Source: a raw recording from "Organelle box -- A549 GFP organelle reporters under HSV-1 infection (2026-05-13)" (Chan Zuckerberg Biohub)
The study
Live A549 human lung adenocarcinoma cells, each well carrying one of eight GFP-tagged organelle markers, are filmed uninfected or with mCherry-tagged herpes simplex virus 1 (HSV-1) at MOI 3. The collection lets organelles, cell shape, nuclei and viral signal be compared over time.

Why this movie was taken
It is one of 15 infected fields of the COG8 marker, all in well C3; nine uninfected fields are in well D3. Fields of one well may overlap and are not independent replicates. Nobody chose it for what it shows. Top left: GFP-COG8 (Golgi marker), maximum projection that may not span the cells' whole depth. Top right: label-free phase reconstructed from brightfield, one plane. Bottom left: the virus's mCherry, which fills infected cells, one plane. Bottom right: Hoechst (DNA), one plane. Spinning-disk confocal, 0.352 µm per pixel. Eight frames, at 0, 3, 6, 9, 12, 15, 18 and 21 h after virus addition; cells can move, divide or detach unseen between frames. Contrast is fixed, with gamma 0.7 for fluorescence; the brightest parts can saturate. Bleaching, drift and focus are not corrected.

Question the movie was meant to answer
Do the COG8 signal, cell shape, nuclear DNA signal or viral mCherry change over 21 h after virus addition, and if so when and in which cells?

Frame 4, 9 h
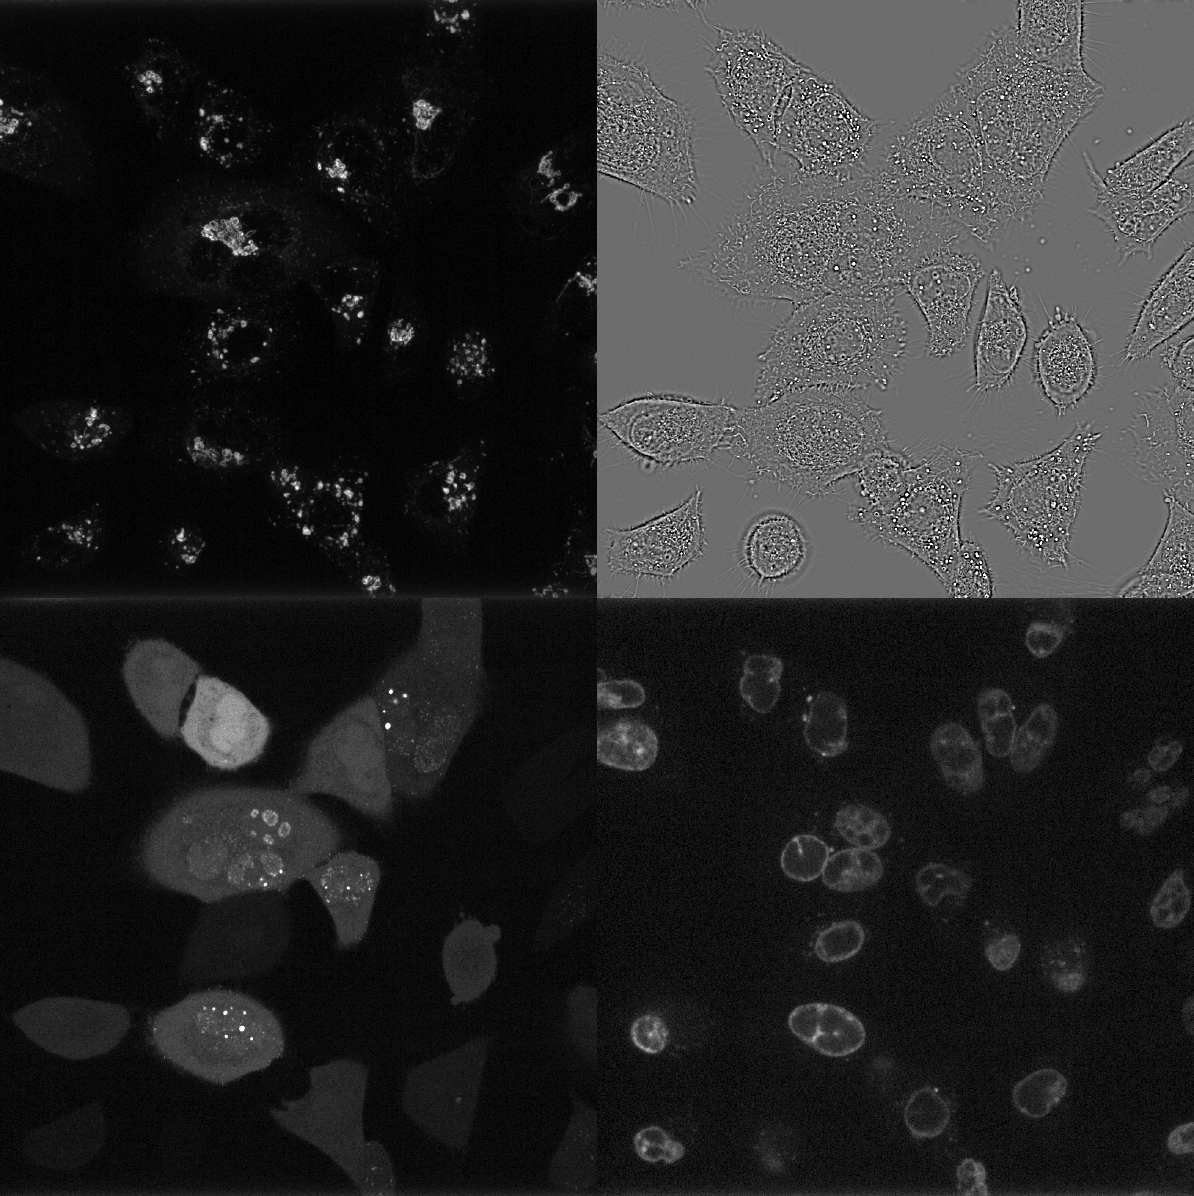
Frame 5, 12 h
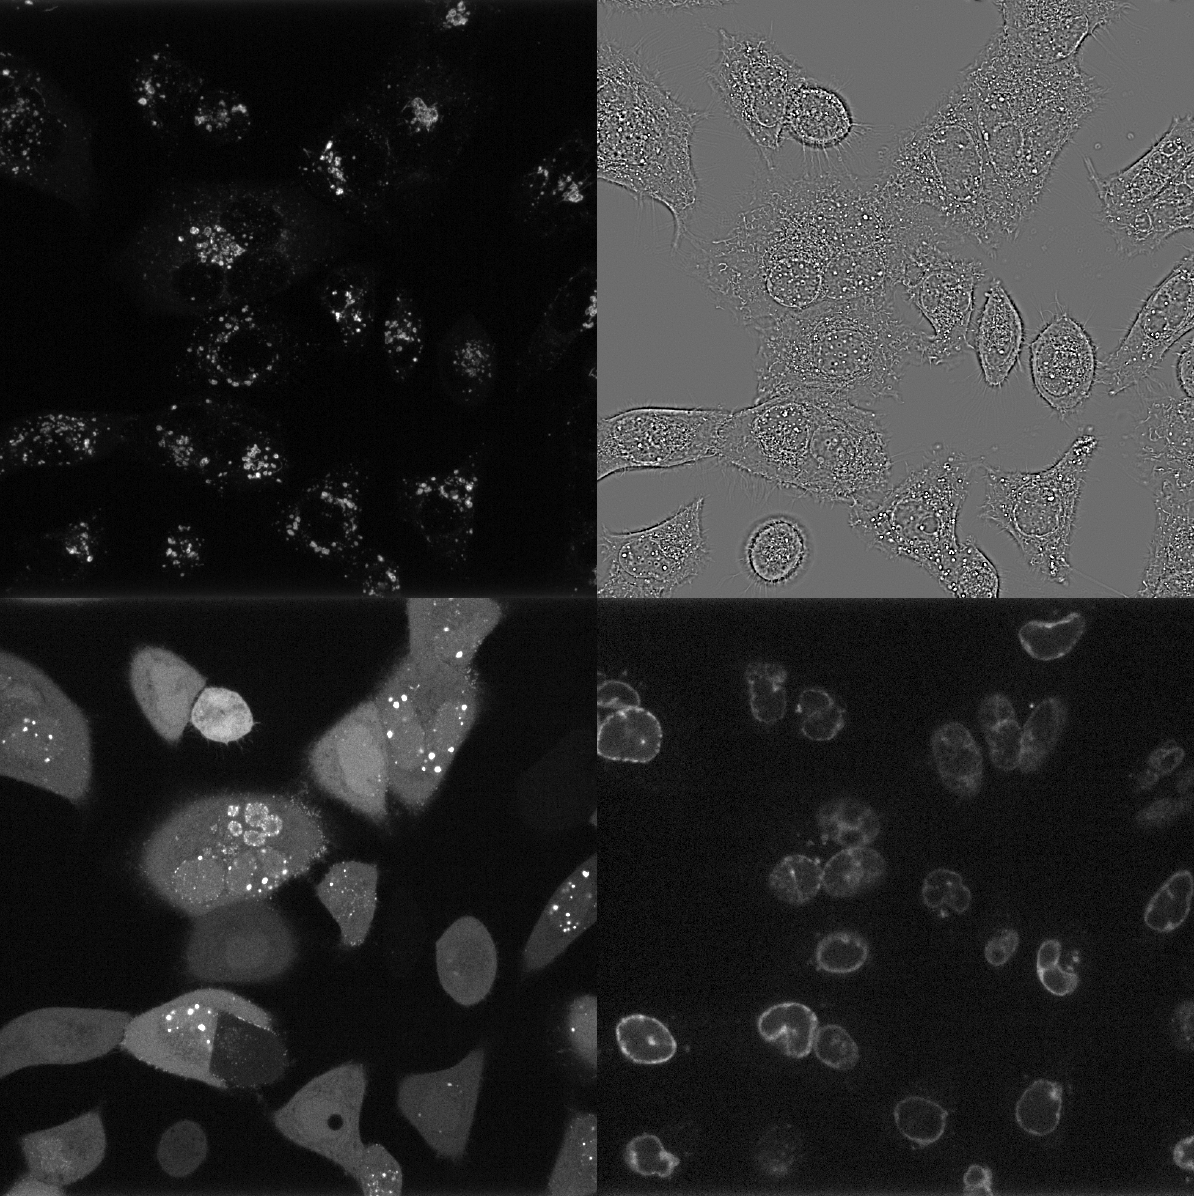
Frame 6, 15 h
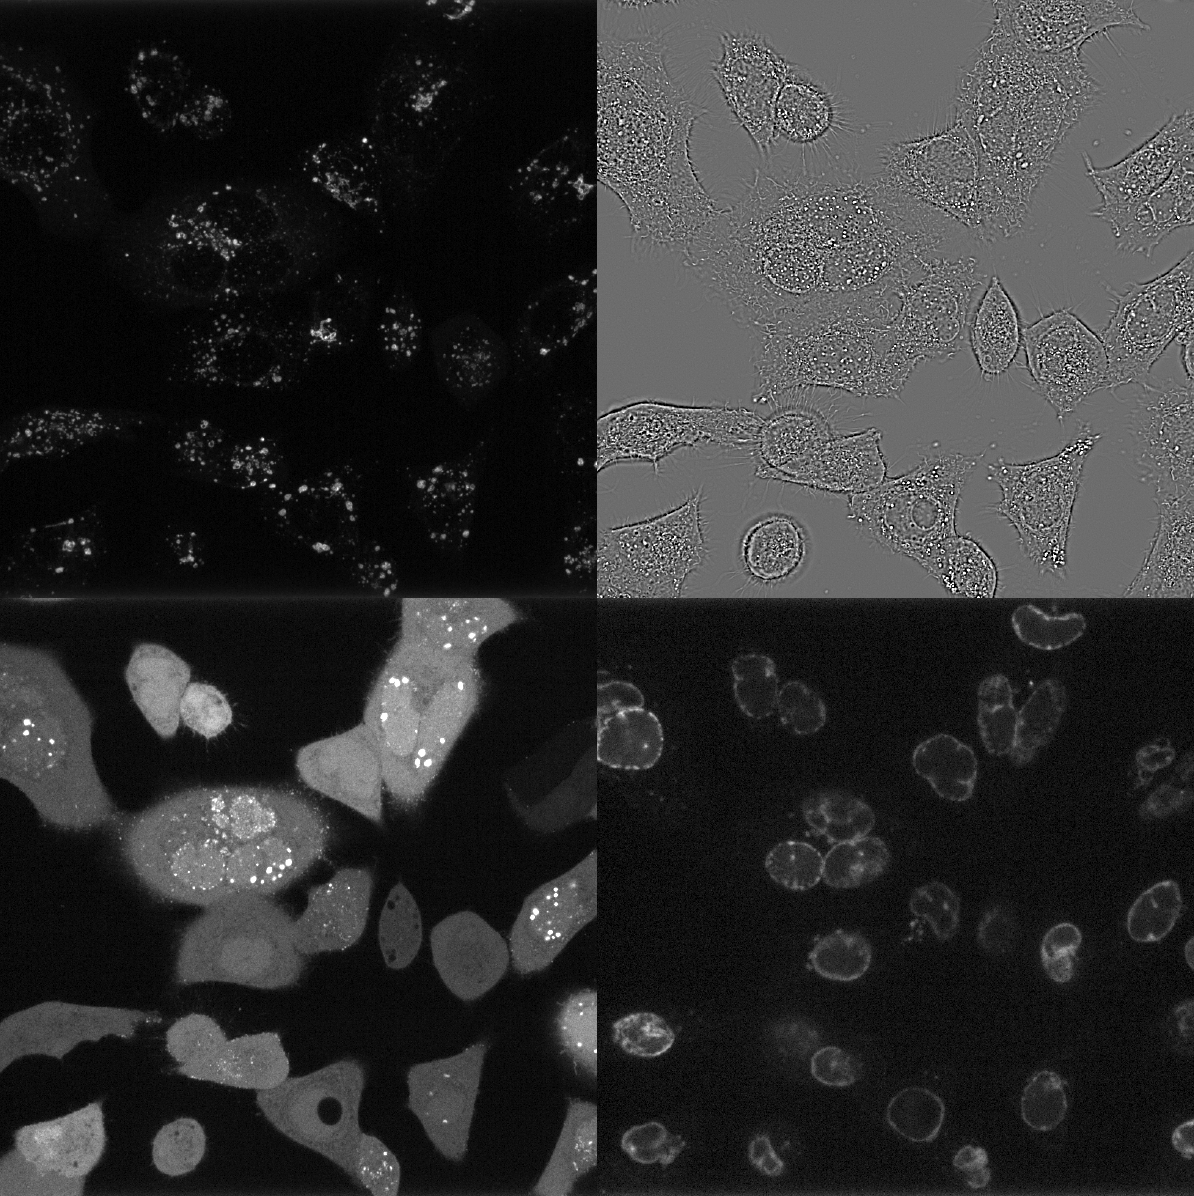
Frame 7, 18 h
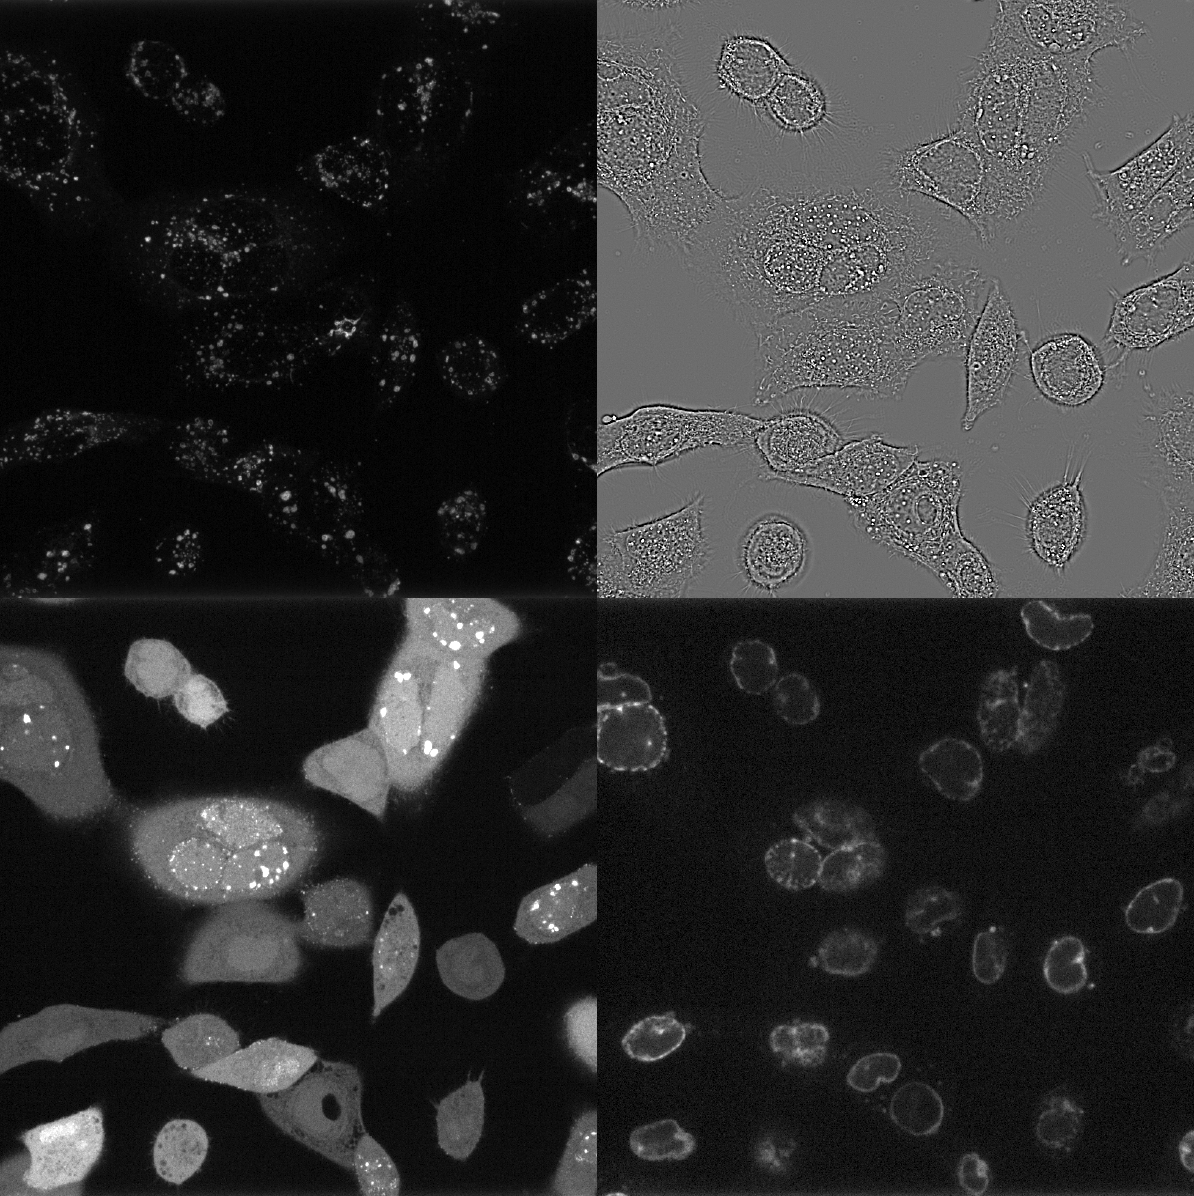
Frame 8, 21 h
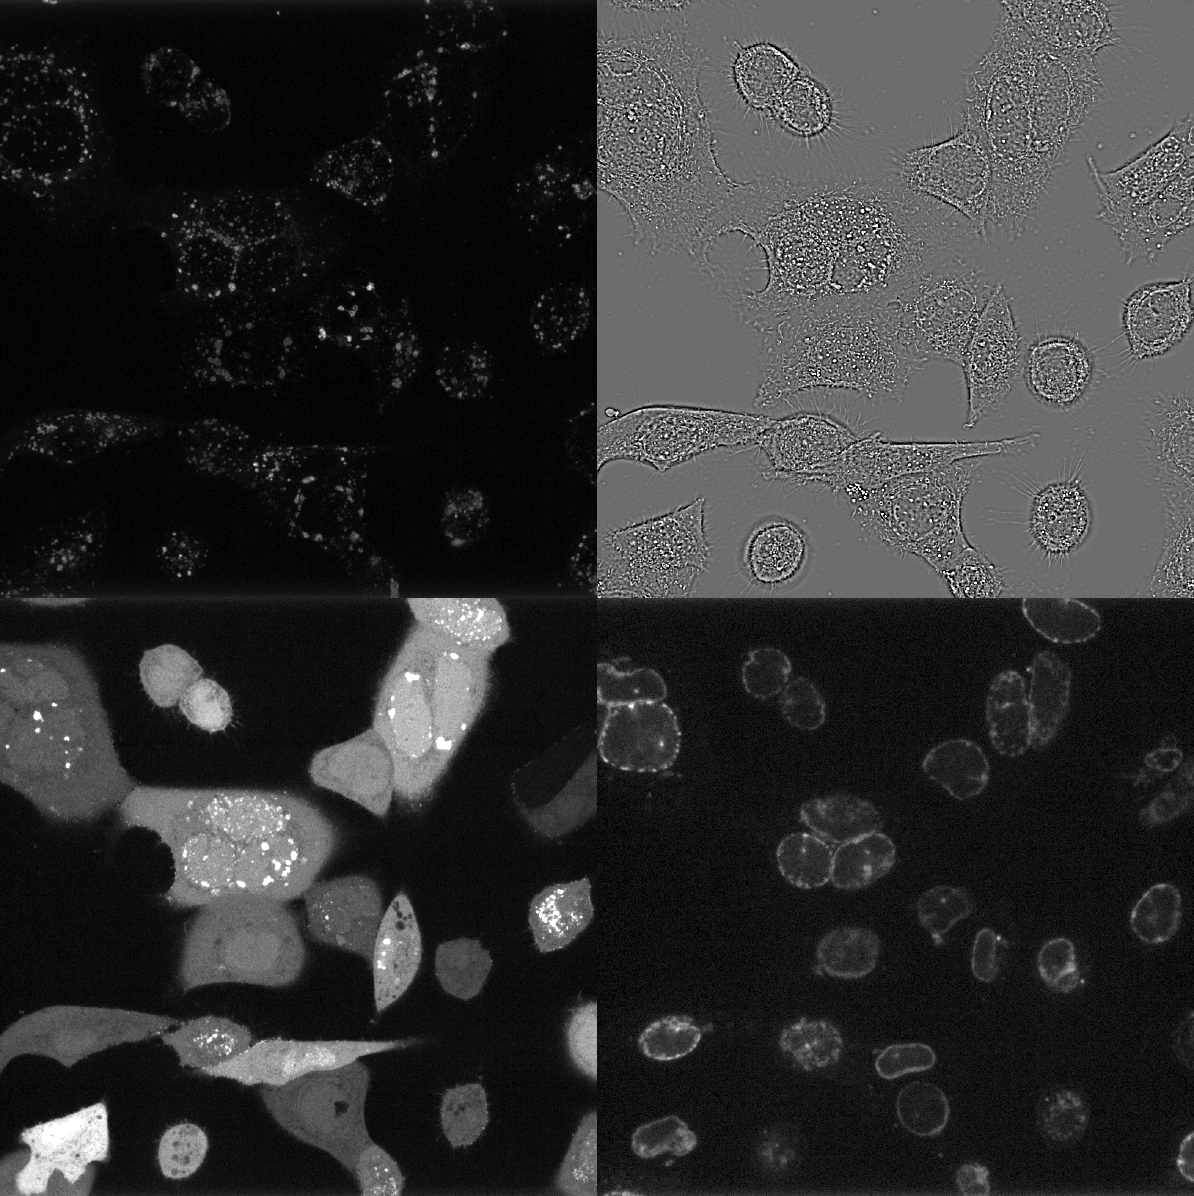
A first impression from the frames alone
Nuclei sharing one cytoplasm build different viral mCherry bodies. Seen: at 9-12 h the upper nucleus holds hollow or granular mCherry rings, while its neighbours hold diffuse signal or compact spots. At 21 h the upper nucleus is a granular mass, one neighbour keeps large spots near its rim, and another has mostly fine grains. Cytoplasmic mCherry is even around all three. Inference: the state of the viral bodies is set within each nucleus, for example by genome dose, entry time or cell-cycle state, and a common protein pool does not equalise it.

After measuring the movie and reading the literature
Nuclei of one infected giant cell look different
At 9 hours, nuclei lying in what looks like one herpes-infected lung cell often looked different in viral signal or DNA (6 of 9 hand-picked cells with several nuclei), but about half of these cells evened out by 21 hours, and the cause was not tested.

What could not be tested comes first: without a viral DNA label, membrane dye or z-stack of mCherry and Hoechst, neither the identity of the bodies, nor the sharing of cytoplasm, nor the cause of the differences is established.

The description itself holds. At 9 h the upper nucleus of the large cell has four mCherry bodies 2-7 µm wide, the larger ones mildly hollow; the lower left is diffuse; the lower right has weak territories and rim spots. Variation is 0.52, 0.19 and 0.46 while surrounding cytoplasm is nearly even, and jittered discs agree.

The DNA channel suggests different stages. The lower left nucleus had rim chromatin by 6 h, the others not. The upper nucleus's bodies lie in DNA-poor places at 9 h (in/out 0.75; 1.4% of rotations as low), though the test fails at 12 h and for the lower right nucleus. They merge and fill the nucleus by 15-18 h, and its variation falls to that of the lower left. Growth and merging are what replication compartments do (PMC6546242). The upper nucleus lay apart at 0-3 h and shares one mCherry outline by 6 h, so fusion after infection, with unequal starts, is the simplest reading. It is inferred.

How general is it? At 9 h, 6 of 9 hand-picked multinucleate cells had measurably different nuclei, 5 of 8 without the discovery cell; by mCherry texture alone, 4 of 9. All are in one well, in three independent areas including the main field. Against lasting independence, main_UR and C2_bi4 were even by 21 h on both measures and C6_LL by eye, and one of three variance tests found nuclei of a cell alike (ICC 0.46, p 0.03; the others 0.23 and -0.05, not significant). The lasting large spots of the lower right nucleus (8.6% saturated pixels against 1-2%) occurred in 1 of 9 cells. They resemble tagged-capsid aggregates (PMC3432071), but the tag is unknown.

Could the data format produce it? The GFP projection does not matter, because mCherry and Hoechst are single slices. A single slice can: lower left core/rim moves 0.53, 1.10, 0.80 with focus. Saturation limits spot size and late texture. Resizing and gamma may blur fine grains but not bodies several µm wide. Three-hour gaps hide the fusion itself.

No paper accompanies the record. What is left as new is comparing nuclei within one apparent HSV-1 syncytium over time; two final searches were refused, so even that is provisional. The claim that each nucleus sets its own state is only partly supported.

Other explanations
1. Intrinsic nuclear fate (genome dose, cell cycle) that a shared pool cannot overcome: about 15% as main cause. For: R keeps large rim spots from 9 to 21 h; C3_2's first binucleate cell keeps one chromatin-filled nucleus to 21 h beside a hollow one. Against: U and L converge, and 3 of 6 mixed cells even out. Dose and cycle untested.
2. One-plane sampling: about 15% as main cause. For: L's Hoechst core/rim reads 0.53, 1.10, 0.80 at 9, 12, 15 h, so focus alone can mimic 'filled' or 'hollow'; U is blurrier. Against: U's bodies and R's spots persist over successive frames. Cannot be excluded without z-stacks.
3. Separate overlapping cells: about 10%. For: no membrane dye; dark seams run between nuclei in some cells at 21 h. Against: no cytoplasmic mCherry step between L, R and U from 6 h, whereas real neighbours show sharp steps.
4. Aggregation of a tagged capsid protein could be what R's spots are; the tag is unknown, and this does not say why one nucleus has more.

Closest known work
Nearest opened: PMC6546242, review: compartments mostly start from single genomes, few per cell, differ in size and shape, grow and coalesce. Same: U's bodies grow and merge. Left as new: comparison over time of several nuclei in one apparent cytoplasm.
PMC3432071 (opened): tagged VP26 forms nuclear aggregates depending on tag, cell type and stage, not replication compartments. Same: compact spots like R's. Differs: no comparison of sister nuclei in passages read; tag here unknown.
PMC7948757 (opened): timestamp reporter stages HSV-1 per cell; no multinucleate analysis in passages read.
PMC3369938 (opened): VZV syncytium, one nucleus reconstructed for capsid cages; fixed, nuclei not compared over time.
PMC13757682 (opened): review of nuclear remodelling; no syncytial comparison in passages read.
Abstracts only: PMC5378911 (chromatin marginalisation), PMC10892784 and PMC12499918 (HSV-1 cell fusion).
Two last searches, on single-cell heterogeneity and on stages within one polykaryon, were refused; the literature check is incomplete.

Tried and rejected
- Variance, 9 h, 21 nuclei in 8 cells: ICC for CV 0.23 (p 0.15), Hoechst core/rim -0.05 (p 0.54), brightest-spot ratio 0.46 (p 0.03). The last says nuclei of one cell do resemble each other, which goes against independence; the first two do not show resemblance. Weak masks (circles, one misplaced, dim cells quantised).
- A check at 21 h flags 6 of 9 cells (mCherry 5, DNA 4). Not relied on: the rim search was too short for swollen nuclei (C6_LL and C2_bi2 flagged but hollow by eye), C8_tri's bottom nucleus is 65% saturated, and the main_UR discs miss the rim spots. The main_UR CV of 1.12 at 9 h is driven by a few bright spots.
- Cells and disc centres were hand-picked, not blind; the 1.5-fold cut-off was mine.
- GFP haze at 3 h (R 20, L 10, U 8): undecided, shells contaminated.
- Fixed-centre Hoechst in C3_2: centres slipped.
- Main field overlap with others: none found (whole-field correlation at most 0.49).

